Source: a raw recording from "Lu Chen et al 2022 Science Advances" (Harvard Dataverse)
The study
Six head-fixed mice were each filmed in six sessions combining air, heat or von Frey filament stimuli to the face with full or trimmed whiskers, using a miniscope and a behaviour camera. Another 18 sessions used fibre photometry. The authors' code scores stimuli, whisking and wiping.

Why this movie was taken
It is the session of mouse c2h6 (awake C57, on a wheel) with whiskers trimmed off and innocuous hand-delivered air puffs (up to 1 s) to the whisker pad every 20-30 s. Puff times were not deposited. Synapsin-GCaMP6f reports calcium in layer 2/3 of barrel cortex, around the C2 barrel, by one-photon imaging. Large left: smoothed local dF/F, broad background changes subtracted (black = each pixel's 30th percentile, white = +4.8%); vessel outlines there can come from motion or blood volume. Top right: raw fluorescence, half size. Bottom right: the mouse; whisk cycles are not resolved, and the tool or a fingertip may enter. Excerpt: 160 frames of 0.2 s (mean of 4 at 20 Hz), 117.0-149.0 s of an 11-min recording, rigidly motion-corrected, contrast fixed per panel. Camera sync is approximate, so sub-second lags are unreliable. Pixel size unknown. The excerpt was not chosen for its content.

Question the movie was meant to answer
Does calcium activity in this field change over the excerpt, where, and is any change related to visible stimulation or movement of the mouse?

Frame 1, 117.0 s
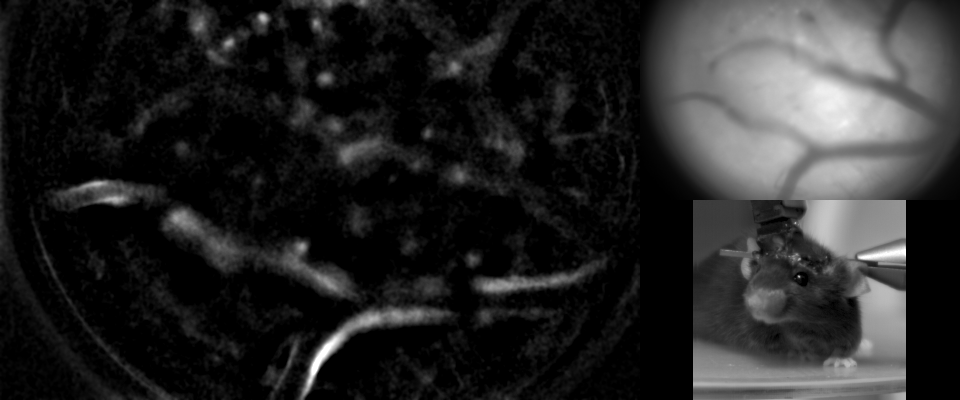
Layer 2/3 of this mouse's barrel cortex holds excitatory and inhibitory neurons that receive touch signals from the whisker pad, relayed through brainstem and thalamus to layer 4 and then upward. Spikes let calcium into a neuron, and synapsin-driven GCaMP6f reports it by brightening within about a tenth of a second and fading over several tenths, so each flash probably summarizes a short burst. One-photon light also collects out-of-focus neuropil, the mesh of axons and dendrites. With the whiskers trimmed, a puff can still bend the stubs and fur and excite skin mechanoreceptors; the experiment asks how the cortex represents this gentle input. Movement and arousal can also change activity here.

At present the cortex shows sparse activity: a few compact, soma-like spots stand above their own baselines, mostly clustered at one margin of the field, while most of the tissue stays near its low level. The long bright bands follow the branching surface vessels seen in raw fluorescence, so they more likely reflect blood volume or residual movement than neuronal firing. The mouse is awake, eye open, with a forepaw resting on the wheel; no puffer is visible near its face, so this looks like spontaneous activity, though a single frame cannot exclude a recent puff or movement.

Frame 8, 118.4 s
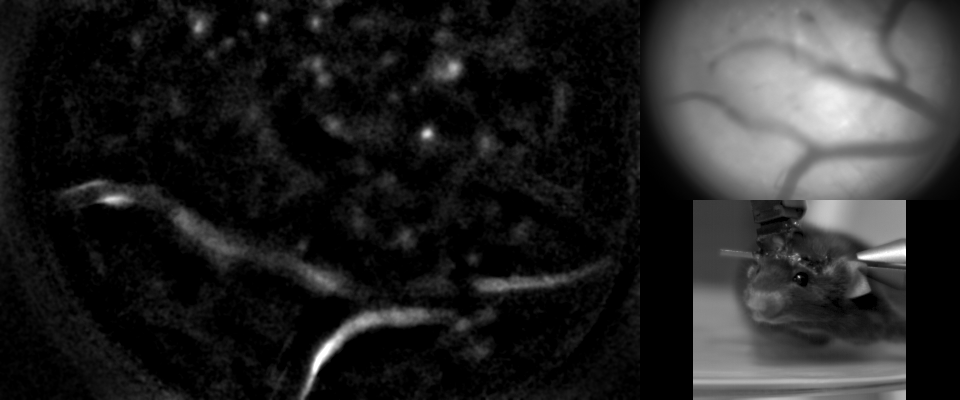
The mouse breaks from rest into vigorous movement, and a few layer 2/3 cells become more active without visible recruitment across the field. It is still through 117.6 s; by 117.8 s its trunk and limbs blur, and by 118.4 s its body has swung to the other side of its fixed head, with the visible ear turned. This looks like a turn or a bout of running. No puffer is visible, but an off-camera puff could have triggered it.

One compact, soma-like spot in mid-field, faint at rest, brightens by 118.0 s and stays bright, and a neighbouring pair toward the upper margin follows, while some earlier spots fade. In other mouse studies, movement brings neuromodulator release, motor input and whisking, which excite some barrel neurons and suppress others; that probably contributes here, though chance firing could also explain so few cells.

No uniform rise is hidden by the background subtraction: raw fluorescence instead falls by about 3% across tissue and vessels alike by 118.2 s. Brain displacement at movement onset is the likeliest reason, as suggested for a similar early dip in some neurons under two-photon imaging [PMC12119086]. The upper vessel band and the field's rim fade together, which fits displacement too.

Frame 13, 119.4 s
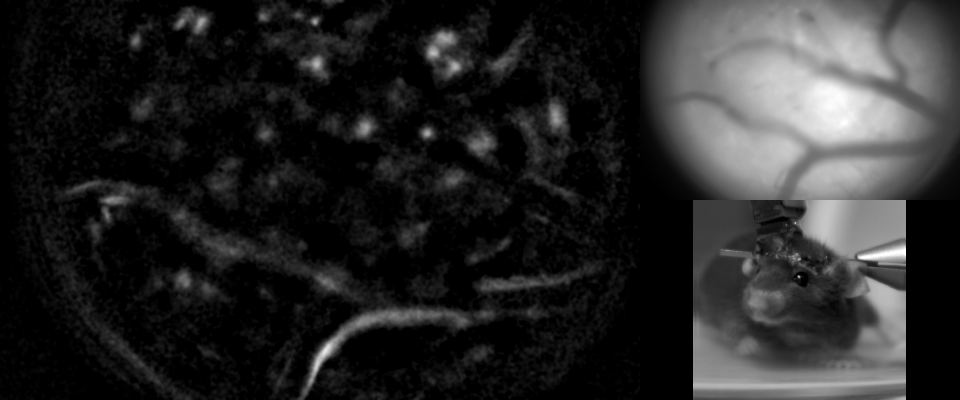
Layer 2/3 activity now spreads to more neurons as the mouse keeps moving. The pair near the upper margin grows from 118.6 s into a tight cluster of several soma-like spots. Other cells nearby and across mid-field brighten by 119.2 s and remain bright, while the mid-field cell that fired first dims. Active sites roughly double over this second, but their onsets are staggered and patchy.

The trunk and limbs stay blurred, and by 119.4 s the body has swung back behind the fixed head. Because cells join over about a second of movement, and no puffer is visible, sustained arousal, motor and self-generated touch input seem likelier than one brief puff, though an off-camera puff remains possible. In another barrel-cortex study, about a third of layer 2/3 neurons increased their activity when mice began to run [PMC6565743].

Beneath these cells, raw fluorescence rises by about 7-8% from its dip at 118.2 s, everywhere in the field and over the vessels too. Summed out-of-focus neuropil calcium could do this, but the rise comes with a shift of the field's rim, so displacement or refocusing may account for part of it. The curved streaks beside the vessels probably reflect the same displacement; the compact spots hold their positions, which favours firing.

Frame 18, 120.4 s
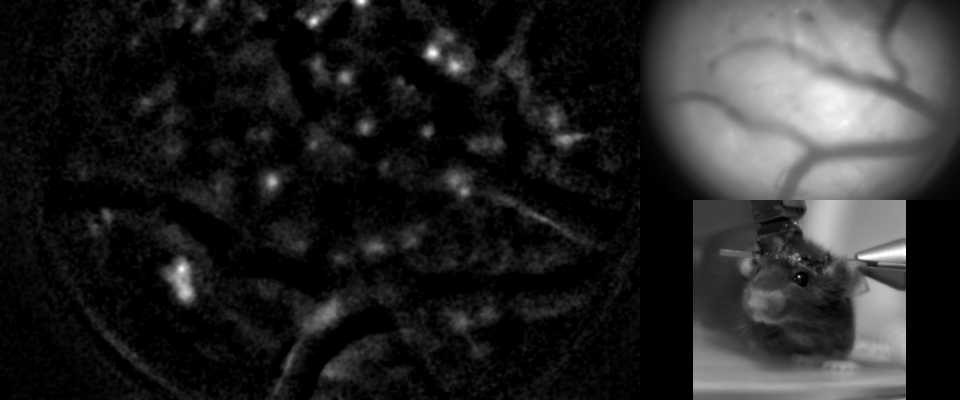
Activity in layer 2/3 spreads a little further and then begins to turn over. Until about 120.0 s more cells brighten than dim; by 120.4 s gains and losses balance. Beyond the lower vessel, a patch that was weak at 119.4 s brightens steadily into an elongated signal, probably two or more adjacent cells firing repeatedly. A soma-like spot in mid-field rises by 119.8 s and holds, and others strengthen near the upper margin. Meanwhile the upper cluster narrows to about two bright spots, and several earlier mid-field cells dim. The mouse keeps shifting its trunk and paws, with no visible puffer, so ongoing movement and arousal remain likelier drivers than one brief puff, although the cells' staggered timing shows no tight link to any particular step.

The lower vessels switch from bright to dark between about 119.6 and 120.2 s, more than two seconds after movement began. They also look wider, by up to about a fifth compared with rest in the lowest branch, while the upper vessel hardly changes. Locomotion dilates pial arterioles in mouse somatosensory cortex [PMC7556878], and extra blood absorbs fluorescence, so hyperaemia is the likelier cause; slight displacement probably adds the paired edges. Raw fluorescence meanwhile falls back by about 4% across the field. The diffuse glow at the vessel junction is doubtful as firing.

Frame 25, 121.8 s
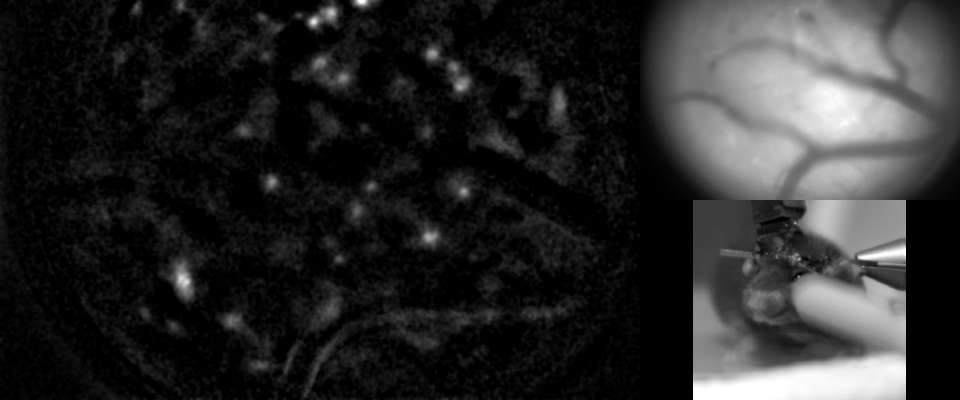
The mouse now meets the first visible candidate stimulus, but layer 2/3 responds, if at all, in only a few neurons. A blunt, hand-held tool, probably the air puffer, enters by 120.6 s and reaches the cheek by 121.0 s. The eyelid narrows at 121.4 s, with the trunk already blurring, and reopens by 121.6 s, a blink that air or contact near the eye could trigger; then the trunk swings to the other side of the fixed head.

One mid-field neuron, not evident at 121.0 s, is bright by 121.4 s and stays so, and a cell nearer the upper margin strengthens by 121.6 s. These cells could be touch-driven, yet similar staggered recruitment preceded the tool, so movement or chance remains possible. Raw fluorescence stays nearly flat during the contact, so there is no sign of a uniform response behind the background subtraction either. The cell beyond the lower vessel was already emerging by 120.6 s, while its elongated neighbour shrinks, consistent with its calcium falling.

The lower vessel's dark band gives way to bright edges within about a second as the vessel narrows by some 4-8%. The band therefore probably follows vessel calibre, with displacement contributing to the edges.

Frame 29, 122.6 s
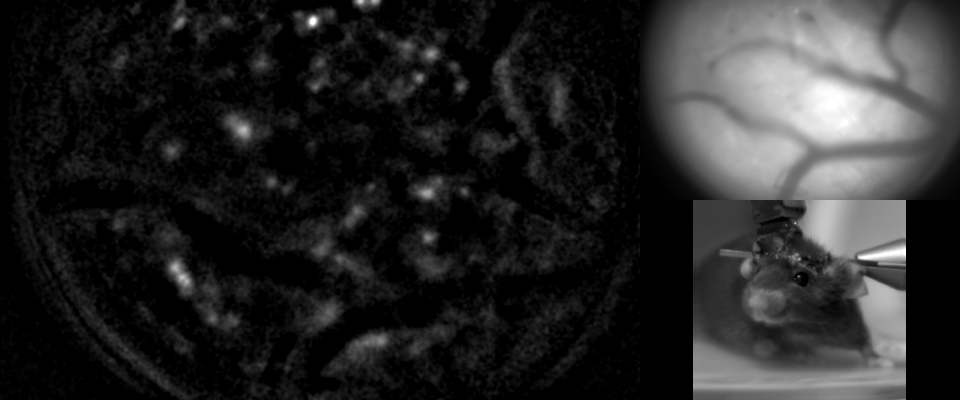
Layer 2/3 begins a broad recruitment as the tool leaves. The tool still touches or nearly touches the cheek at 122.0 s and is gone by 122.2 s. At first a few cells replace one another: one soma-like spot in the upper mid-field, already faint at 121.8 s, brightens from 122.0 s and keeps growing, which suggests repeated spiking, while several cells that were bright during contact dim. From 122.4 s gains far outnumber losses. By 122.6 s about twenty compact sites among the upper field, mid-field and the tissue between the vessels have brightened within 0.6 s and almost none have dimmed, although each is still weak.

The cells rise over several tenths of a second and not in one volley, starting about a second after the blink. Touch or an aversive, arousing reaction could have set this off. However, the mouse is also shifting its trunk and paws, ending with its body on the other side of its fixed head, so movement remains equally plausible. The eye is wide open after withdrawal. Raw fluorescence rises by about 3% across the field from 122.0 s, but the field's rim shifts at the same time, so this is not secure evidence of neuropil activity.

Dark bands along the lower vessels emerge as these vessels widen again, consistent with hyperaemia; the arcs at the rim reflect brain displacement.

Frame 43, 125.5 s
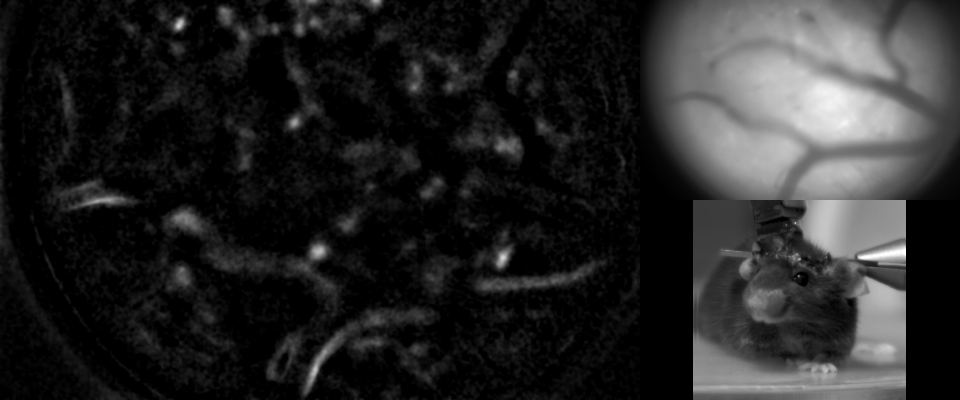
Layer 2/3 reaches the peak of a broad bout of firing as the mouse comes to rest, then quiets to a few persistent cells. Recruitment is fastest at 122.8-123.0 s, while the mouse is still shifting, and the most sites are active at 123.4-123.8 s, as it settles with its paws planted; about half of these have faded by 125.5 s. Soma-like spots brighten beside and beyond the lower vessel, a cluster lights up near the upper branch vessel, and many compact cells join in the upper field, away from the widest vessels. The later fading is consistent with spiking slowing and calcium being cleared. The cell beside the lower vessel peaks near 124.0 s and lingers, while another farther along strengthens until about 125.1 s, probably by continued firing during stillness. Because the bout starts before the stop and soon after the tool leaves, the stop did not start it; a delayed puff response, arousal and the preceding movement cannot be separated.

Dark bands along the large vessels deepen by 123.0-123.6 s and outlast the movement, reversing along the lower vessels by 125.5 s. The lower vessels widen together to an apparent width about 10-30% above rest near 123.8 s and then narrow, with no matching rim shift, which makes hyperaemia the main explanation. The diffuse glow flanking them is probably largely a by-product of background subtraction, not firing.

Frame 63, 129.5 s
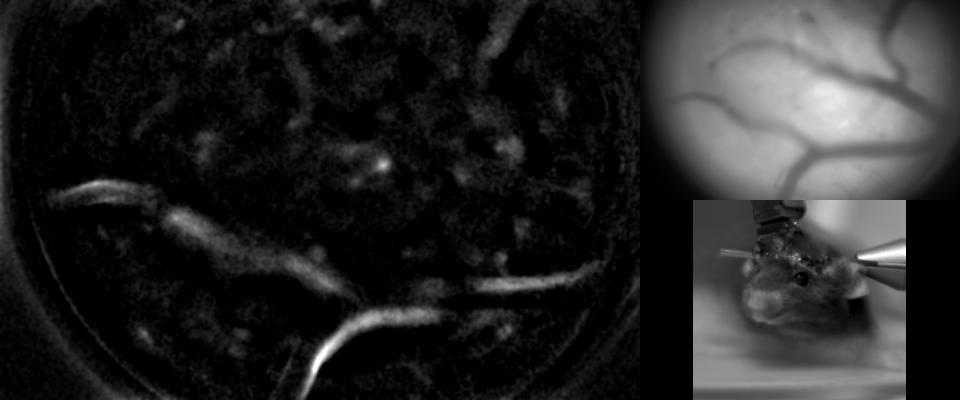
With the mouse resting, layer 2/3 settles into sparse firing that a few neurons share in turn, with only about a fifth as many active sites as at the 123.6 s peak. The paws stay planted and no tool is visible through 129.1 s. The cell beside the lower vessel dims by about 126.9 s, and the one farther along follows by 128.1 s, as expected when spiking slows and calcium is cleared. Beyond mid-field, another cell strengthens by 126.1 s and stays bright to about 127.5 s before weakening. This turnover without visible movement or stimulus is probably spontaneous, though unresolved whisker-stub motion could contribute.

A mid-field cell brightens from 128.9 s and is nearly at its peak by 129.1 s, while the mouse is still; it is already declining at 129.5 s, when the trunk and limbs blur in renewed movement. Visible movement therefore did not start this burst, although preparation for movement could have.

The lower vessels narrow steadily to their resting width by about 127 s and hold it, and their bands brighten as at 117.0 s, which supports blood volume falling after movement. Raw fluorescence also sinks by about 3% across the field during rest and further as movement begins, consistent with less neuropil activity, though slow focus drift remains possible.

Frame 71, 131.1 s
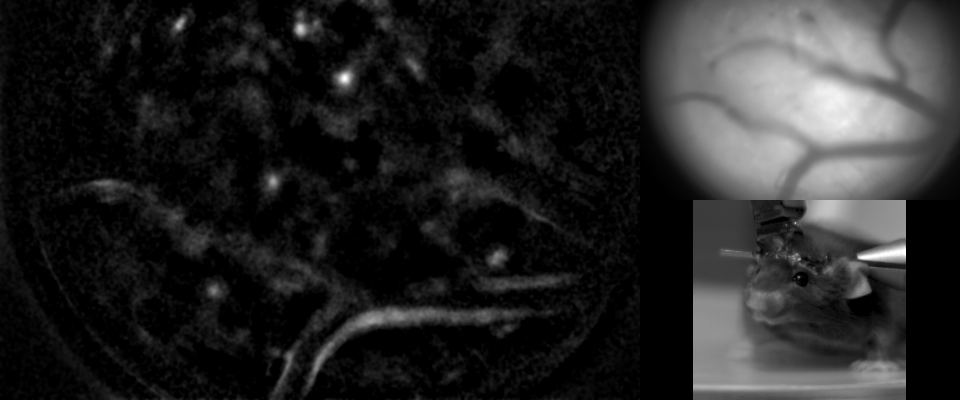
A new group of layer 2/3 neurons becomes active during the mouse's bout of movement, recruited in sequence, not together. The trunk and limbs blur until about 130.1 s, when small spots near the upper margin begin to brighten. A forepaw is planted from 130.3 to 130.9 s, but the trunk keeps shifting; over this time one mid-field cell and another nearer the upper margin rise by 130.5 s, and a cell at that margin and one beyond the lower vessel follow by 130.9 s. Their growing signals suggest repeated spiking. The mid-field cell bright at 129.5 s fades as they rise.

No puffer is visible, so movement, arousal or postural touch are likelier drivers, though spontaneous turnover remains possible. The cells start about a second after movement began near 129.3 s, a similar delay to that of the first bout. Raw fluorescence rises with them by about 6% from its low at 129.7 s, partly perhaps through neuropil calcium and partly through the brain shifting back.

The lower vessel bands hold until 130.5 s, then dim by 130.9 s as those vessels begin to widen, more than a second after movement began. This lag favours hyperaemia over direct displacement. Faint haze between cells may be neuropil activity or a by-product of background subtraction.

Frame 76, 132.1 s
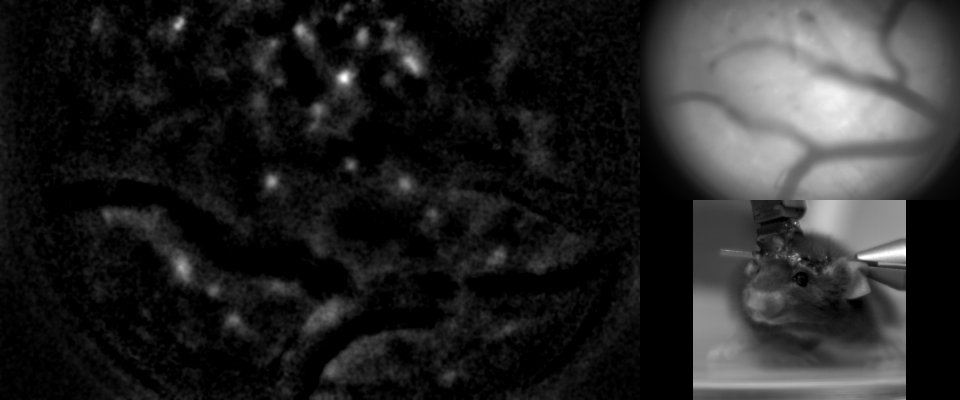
Layer 2/3 recruits more neurons as the mouse keeps moving, while several already active cells keep their signal. Near the upper margin, a few soma-like spots grow into a tight cluster from 131.5 s, beside a cell that stays bright throughout, probably through continued spiking. Two mid-field cells emerge in turn, one by 131.5-131.7 s and the other by 132.1 s. Across the long vessel, one cell dims as a neighbour brightens from 131.9 s. The trunk swings by 131.5 s and the limbs blur again by 131.9-132.1 s; no puffer is visible, so movement or arousal probably contributes, although no single step matches the onsets.

The lower vessels turn from bright to dark by 131.7 s, then deepen, and their apparent width peaks near 132.1 s at about 10-20% above rest. This comes two to three seconds after movement resumed at 129.3 s, repeating the delay of the first bout and strengthening the case for hyperaemia, although the concurrent swing could add displacement. The diffuse glow flanking the vessels rises as they darken, so background subtraction probably explains much of it.

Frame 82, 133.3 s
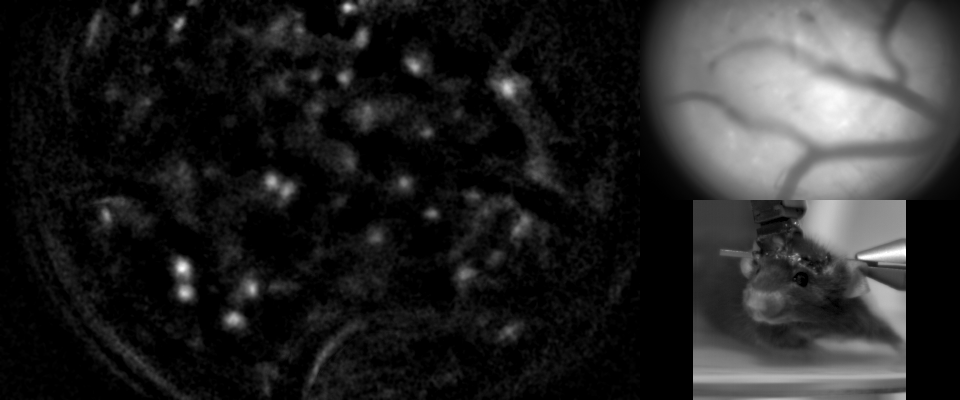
Layer 2/3 activity shifts toward mid-field and the tissue beyond the lower vessel while the mouse keeps moving. Beyond that vessel, two cells strengthen by 132.5 s, a third emerges right beside one of them from 132.7 s and grows, and a fourth follows by 133.1-133.3 s. In mid-field, a neighbour joins an already active cell, making a distinct pair by 132.9 s. Much of the upper cluster dims, consistent with slowing spikes and calcium clearance, but gains still outnumber losses across the field. The trunk swings and the paws step throughout, with no visible puffer, so sustained movement or arousal probably contributes; the staggered onsets argue against one shared sensory volley.

The lower vessel's dark bands clear by about 132.7-132.9 s despite continuing movement, as the vessels narrow partway back toward rest. Dilation can subside during prolonged movement, so this does not contradict hyperaemia. The upper vessel darkens while its width stays constant, and rim arcs appear, which favours displacement or a focus shift there; raw fluorescence rises by about 5% with that shift. The spot on the brightening branch-vessel band is therefore uncertain as firing.

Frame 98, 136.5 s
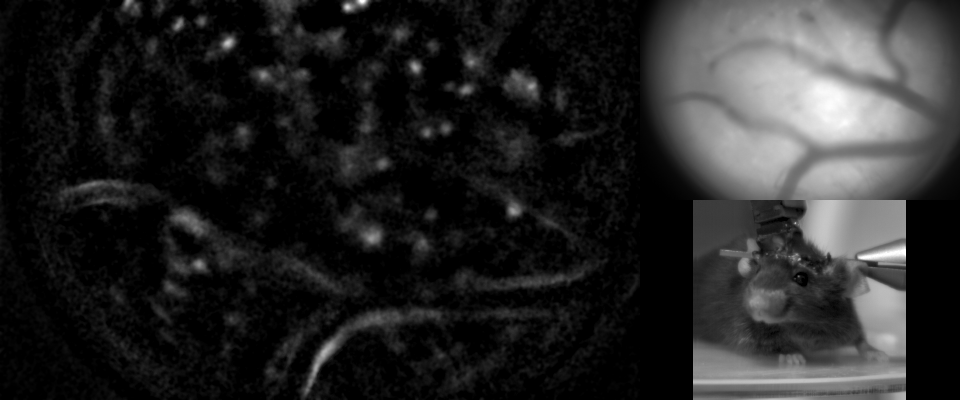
Layer 2/3 reaches a second broad bout as the mouse slows, and then a different, smaller set of neurons stays active at rest. Recruitment is greatest at 133.7-134.1 s, while trunk and paws are still moving, with many cells bright across the upper field and mid-field; by 136.5 s roughly half have faded. The forepaws stop only by about 135.1 s, and no puffer is visible. The cells beyond the lower vessel and the mid-field pair fade by 134.9-135.5 s, consistent with slowing spikes and calcium clearance. Meanwhile a cell beside the upper vessel emerges by 134.3 s, peaks near 134.9 s and declines; it outlasts the vessel-edge streaks, which favours firing. Another cell, already bright at 133.9 s, is joined by a neighbour by 134.9 s. Movement and arousal probably begin this bout; postural touch or spontaneous turnover could sustain it.

By 135.5 s a grainy patch wider than a soma lights up near the branch vessel, then weakens by 136.5 s. It may be superficial dendrites or several overlapping cells.

Raw fluorescence and the rim shift peak together at 133.7 s and relax as the rim arcs vanish with the body swing, supporting displacement. The lower vessels brighten and narrow slightly from 135.9 s during stillness, consistent with delayed blood-volume recovery.

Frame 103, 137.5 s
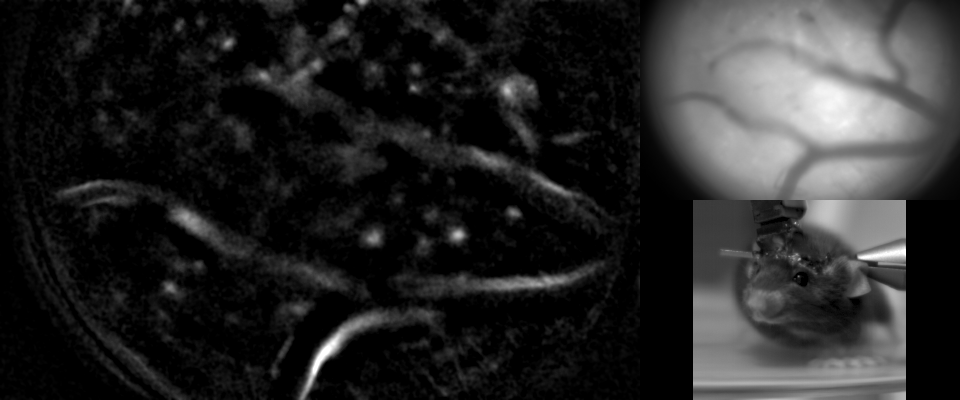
Layer 2/3 adds very few neurons as the mouse breaks from rest into a new bout of movement. The paws are planted at 136.5 s, the trunk and limbs blur by 136.7 s, and the body then swings behind the fixed head. Between the upper and lower vessels, one cell that was not evident at rest is clear by 136.9 s and keeps brightening, which suggests repeated spiking. Its onset fits movement or arousal, though one cell could coincide by chance. No puffer is visible and the eye stays open, so nothing points to a puff.

A nearby cell, active before the movement, stays bright, while a mid-field pair and several upper cells fade by 137.3-137.5 s. Slowing spikes could explain this, but so could a focus shift: the upper vessel band and rim arcs emerge together at 137.3 s, favouring brain displacement. The grainy patch near the branch vessel persists, but its new tail along that vessel is doubtful as firing.

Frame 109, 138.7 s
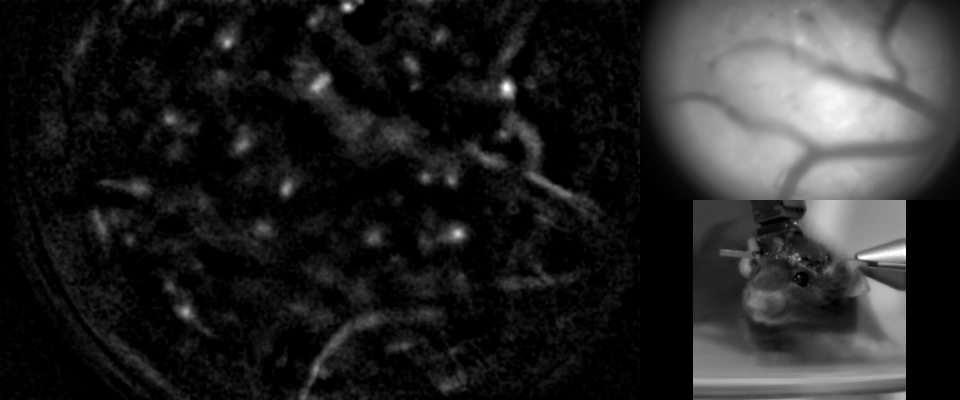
Layer 2/3 adds a modest number of neurons, scattered over the field, about a second or more after the mouse began moving. A pair beneath the upper vessel emerges from 137.9 s; between the vessels and in mid-field, soma-like spots rise by 138.3 s and grow, and a cell beyond the lower vessel and another along the upper vessel strengthen by 138.5-138.7 s. Other cells fade, so the net gain is small compared with the earlier bouts. The trunk swings to the other side of the fixed head at 138.1-138.3 s, with the eye open and no puffer visible, so sustained movement, arousal or self-generated touch probably contributes. Staggered onsets argue against one puff-evoked volley.

Within the grainy patch near the branch vessel, one compact spot, already brightening by 137.5 s, keeps growing as the surrounding glow fades, so at least part of it is probably a soma.

The lower vessels lose their bright bands from 138.3 s as they widen by about 5-10%, roughly 1.6 s after movement onset, consistent with delayed hyperaemia. The upper vessel keeps its width, so its changing edges fit displacement with the swing, which could also unmask cells.

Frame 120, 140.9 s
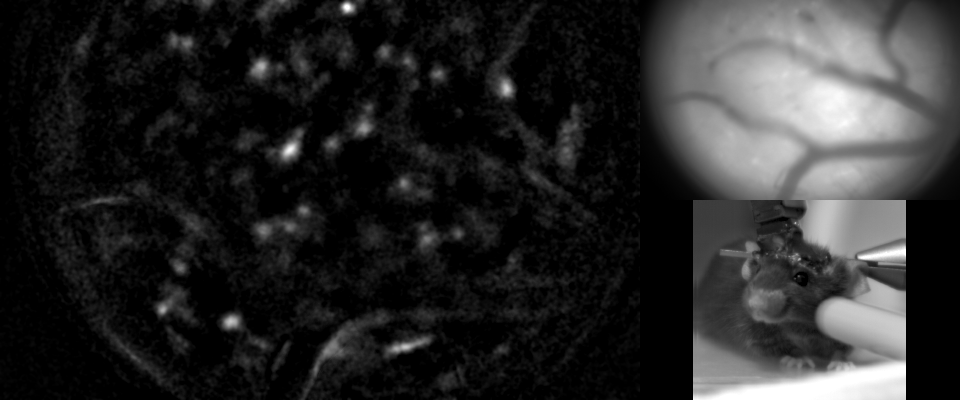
Layer 2/3 keeps turning over through the movement, then several cells strengthen as the mouse stops and the tool returns. While the trunk swings, a cluster between the vessels flares by 139.5 s and shrinks after 140.1 s, and the pair beneath the upper vessel peaks near 139.1 s and fades, as expected when spiking slows. A mid-field pair and an upper cell emerge by 139.9-140.1 s, before any tool is visible, so movement, arousal or spontaneous firing is likelier for them.

The paws are planted and the tool is near the cheek by 140.5 s; it overlaps the cheek by 140.9 s, with the eye open. One mid-field cell, faint at 140.1 s, brightens across this approach, as does a cell beyond the lower vessel that had already emerged. A puff could have contributed, but so could the stop itself, and no synchronous field-wide volley appears.

The upper vessel bands return by 140.5 s and partly fade by 140.9 s, too quickly for simple blood-volume recovery, so displacement or refocusing probably contributes. The streak beside the lower vessel is doubtful as firing.

